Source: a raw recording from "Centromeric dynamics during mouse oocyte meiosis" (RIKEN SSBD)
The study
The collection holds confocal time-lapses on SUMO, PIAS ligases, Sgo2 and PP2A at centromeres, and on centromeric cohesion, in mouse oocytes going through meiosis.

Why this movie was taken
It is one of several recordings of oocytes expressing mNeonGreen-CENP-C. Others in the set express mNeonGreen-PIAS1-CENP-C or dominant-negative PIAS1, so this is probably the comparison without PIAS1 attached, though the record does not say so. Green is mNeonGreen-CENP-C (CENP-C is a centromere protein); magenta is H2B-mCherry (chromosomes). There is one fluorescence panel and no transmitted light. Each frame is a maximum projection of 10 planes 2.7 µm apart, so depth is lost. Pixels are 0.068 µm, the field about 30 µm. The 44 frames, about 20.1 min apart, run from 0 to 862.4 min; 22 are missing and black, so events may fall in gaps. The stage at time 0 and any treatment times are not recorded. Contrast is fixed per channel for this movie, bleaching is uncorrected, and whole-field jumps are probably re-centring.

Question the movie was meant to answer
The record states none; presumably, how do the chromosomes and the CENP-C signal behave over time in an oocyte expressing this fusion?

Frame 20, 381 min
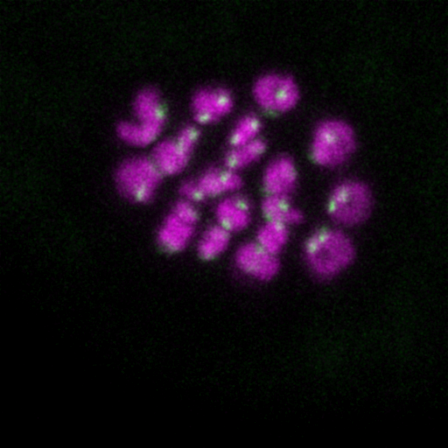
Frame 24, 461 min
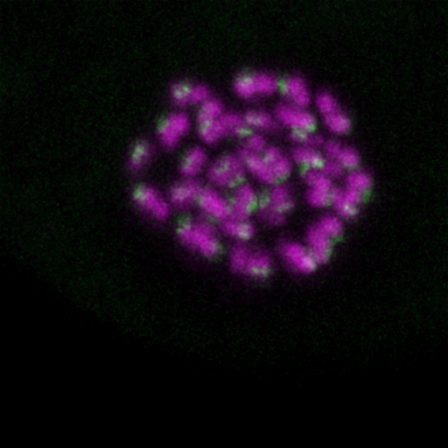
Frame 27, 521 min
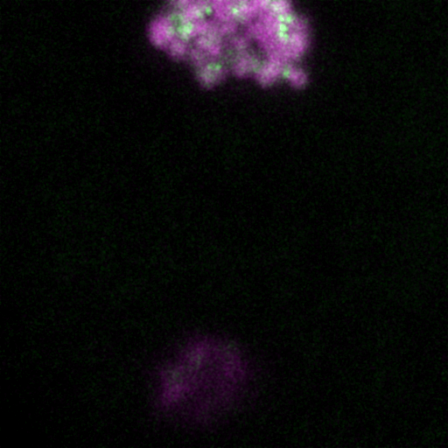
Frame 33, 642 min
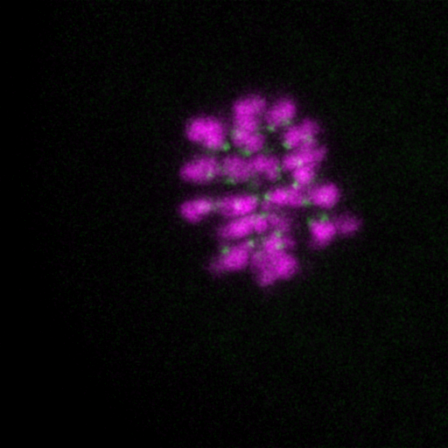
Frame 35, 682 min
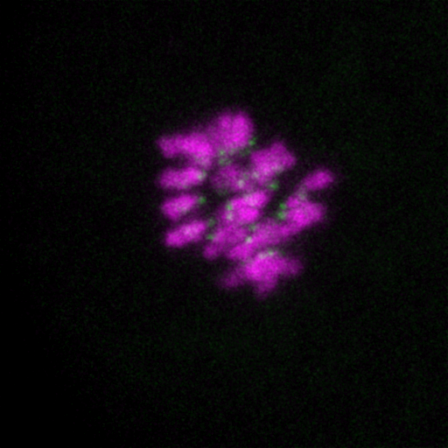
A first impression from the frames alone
CENP-C transiently coats whole chromatin between the two meiotic divisions. At 521 min the fusion covers the entire crowded mass in addition to centromeric spots, about four times higher relative to H2B-mCherry than at 461 min. One frame later (about 20 min) it is confined to spots again, while the chromatin stays compact. The surrounding cytoplasm does not brighten, so a general rise in signal does not explain it. In other vertebrate systems Cdk1 phosphorylation of CENP-C favours its binding to CENP-A nucleosomes. A Cdk1 dip at exit from meiosis I could therefore briefly relax that specificity and let excess fusion bind general chromatin; this cause is inferred. If so, CENP-C would act as a live readout of the interval between divisions, and the loss within 20 min would date Cdk1 recovery. Earlier notes say a second oocyte with this fusion did the same.

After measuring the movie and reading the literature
Centromere protein briefly coats whole chromosomes after meiosis I
In all three mouse oocytes that divided while being filmed, a fluorescent version of the centromere protein CENP-C spread over the whole chromosomes just after the first meiotic division and then mostly left them again; the cause, and whether the natural protein does this, are untested.

No test of cause could be run: no kinase sensor, CENP-C mutant, expression series or endogenous staining exists in this set.

What is seen is firm. CENP-C marks centromeres, and for most of this movie the fusion does so. At 521 min, after homologues separate, the whole chromatin mass is green; by 542 min it is nearly back to spots. Non-spot green relative to H2B is 0.128, 0.449 and 0.157 at 461, 521 and 542 min. Every frame is a maximum projection, so I asked whether depth, thickness or exposure could produce this. The gain holds at matched H2B brightness, chromatin-bound green per H2B rises from 0.25 to 0.60, and centromere spots, which depth or exposure would brighten equally, barely change. More fusion is on the chromatin. L2 alone gives just one coated, edge-cut frame.

The late coat appears in 3 of 3 dividing oocytes, two with CENP-C and one with PIAS1-CENP-C. L16 jumps from 0.198 to 0.52-0.67 for five frames, then drops to 0.270 within 15 min; L5 rises only from 0.111 to 0.248. Two of two undivided CENP-C oocytes show no late rise, even when L20's plate becomes compact.

The first reader missed an earlier coat. Non-spot green jumps as chromosomes condense in 3 of 4 CENP-C movies (to 0.81, 0.94 and 0.53) and decays over hours. L2 shows just a weak early rise, with a frame missing. L5 is coated from its first frame, with the nucleolus still visible. So the coat is not a special mark of the interval between divisions.

Why is inferred. Falling Cdk1 activity or rising phosphatase at anaphase fits, and Repo-Man moves to bulk chromatin at anaphase that way in mitosis. Against this, CENP-C is little on chromatin at the germinal-vesicle stage, when Cdk1 should also be low; and the chicken-cell work shows that CDK1 phosphorylation favours CENP-A binding, not that its absence gives arm binding. Excess expression or a DNA-binding fragment may be required. The two daughter sets clear at different rates in L5, and the second mass in L2 looks barely coated though out of focus. SUMO activity is possible but less favoured.

The record does not mention the coat. The probable source, Ding et al. 2018, could not be read. New beyond Repo-Man is that a CENP-C fusion does this in oocytes between the divisions. It is real and repeatable in three cells; endogenous relevance and use as a Cdk1 readout are open.

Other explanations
1. Excess expression as a necessary condition. For: exogenous fusion, coat strength varies between oocytes. Against as sole cause: level alone does not explain loss in 15-20 min. Untested; 65%, compatible with the leading view.
2. The construct is a DNA-binding fragment. For: PMC8629431 used a Cenp-C DNA-binding sequence to target TEV protease. The record does not describe the construct. About 30%, overlapping 1.
3. Post-anaphase SUMO/PIAS activity. For: dataset theme, and Ding et al. 2018 as cited in PMC12436617. Against: an early coat also occurs in meiosis I, and added PIAS1 does not strengthen the late one (L5 rises 0.111 to 0.248, 2.2 fold; cross-construct, n = 1). No SUMO block seen in a dividing oocyte. About 15%.
4. Different daughter-set or polar-body environment. For: in L5 one set falls 0.257 to 0.065 over frames 29-32 while the other goes 0.317 to 0.252; in L16 one clump stays at 0.42 against 0.21 at frame 59. Which is the polar body was not established. May shape clearance, not onset; 10%.
5. Projection, depth, compaction, blur or bleed-through. Matched H2B, summed ratio and spot excess all go against. Under 5%.
6. A single bad exposure. Five consecutive coated frames in L16. Under 3%.

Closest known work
Nearest: PMC3480639 (opened; Repo-Man). Kept off chromatin in early mitosis, relocates abruptly to bulk chromatin at anaphase onset; CDK inhibition does the same. Same: whole-chromatin coat after anaphase. Differs: mitosis, a phosphatase subunit, causal tests done. What is left as new is that a CENP-C fusion shows this in oocytes at the meiosis I-II transition, and clears before metaphase II.
PMC8942963 (opened; cites Watanabe 2019): CDK1 phosphorylation promotes CENP-C binding to CENP-A nucleosomes in DT40. Same protein and kinase; the passages read report no bulk-chromatin coat and no meiosis.
PMC8629431 (opened): mouse oocytes with H2B-mCherry and eGFP-CENPC filmed through divisions. Same setup; passages read mention no coat. Its movies, not available here, would be the best independent test.
PMC12436617 (opened): cyclin B1-Cdk1 proposed to recede only partially between divisions; cites Ding 2018.
PMC13679647 (opened): exogenous CENP-C in mouse oocytes; no coat in passages read.
PMC6416240 (opened): Cdk1 in oocyte meiosis I; background.
PMC10721191 (abstract only): Drosophila prophase CENP-C; no coat mentioned.

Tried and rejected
Bleed-through, compaction, saturation and blur rejected as main causes; depth and exposure rejected with spot excess as internal control; spot threshold made no difference. Single bad frame rejected by L16. PIAS1(dn) L36: signal on chromatin is below cytoplasm, but it never divides, so not a control for anaphase. Sister-set comparison in L2 inconclusive because of focus. My earlier statement that the early coat appears in 4 of 4 movies at nuclear breakdown is withdrawn: a rise is scored in 3 of 4 CENP-C movies, L2 is weak, and L5 is coated before the first frame.

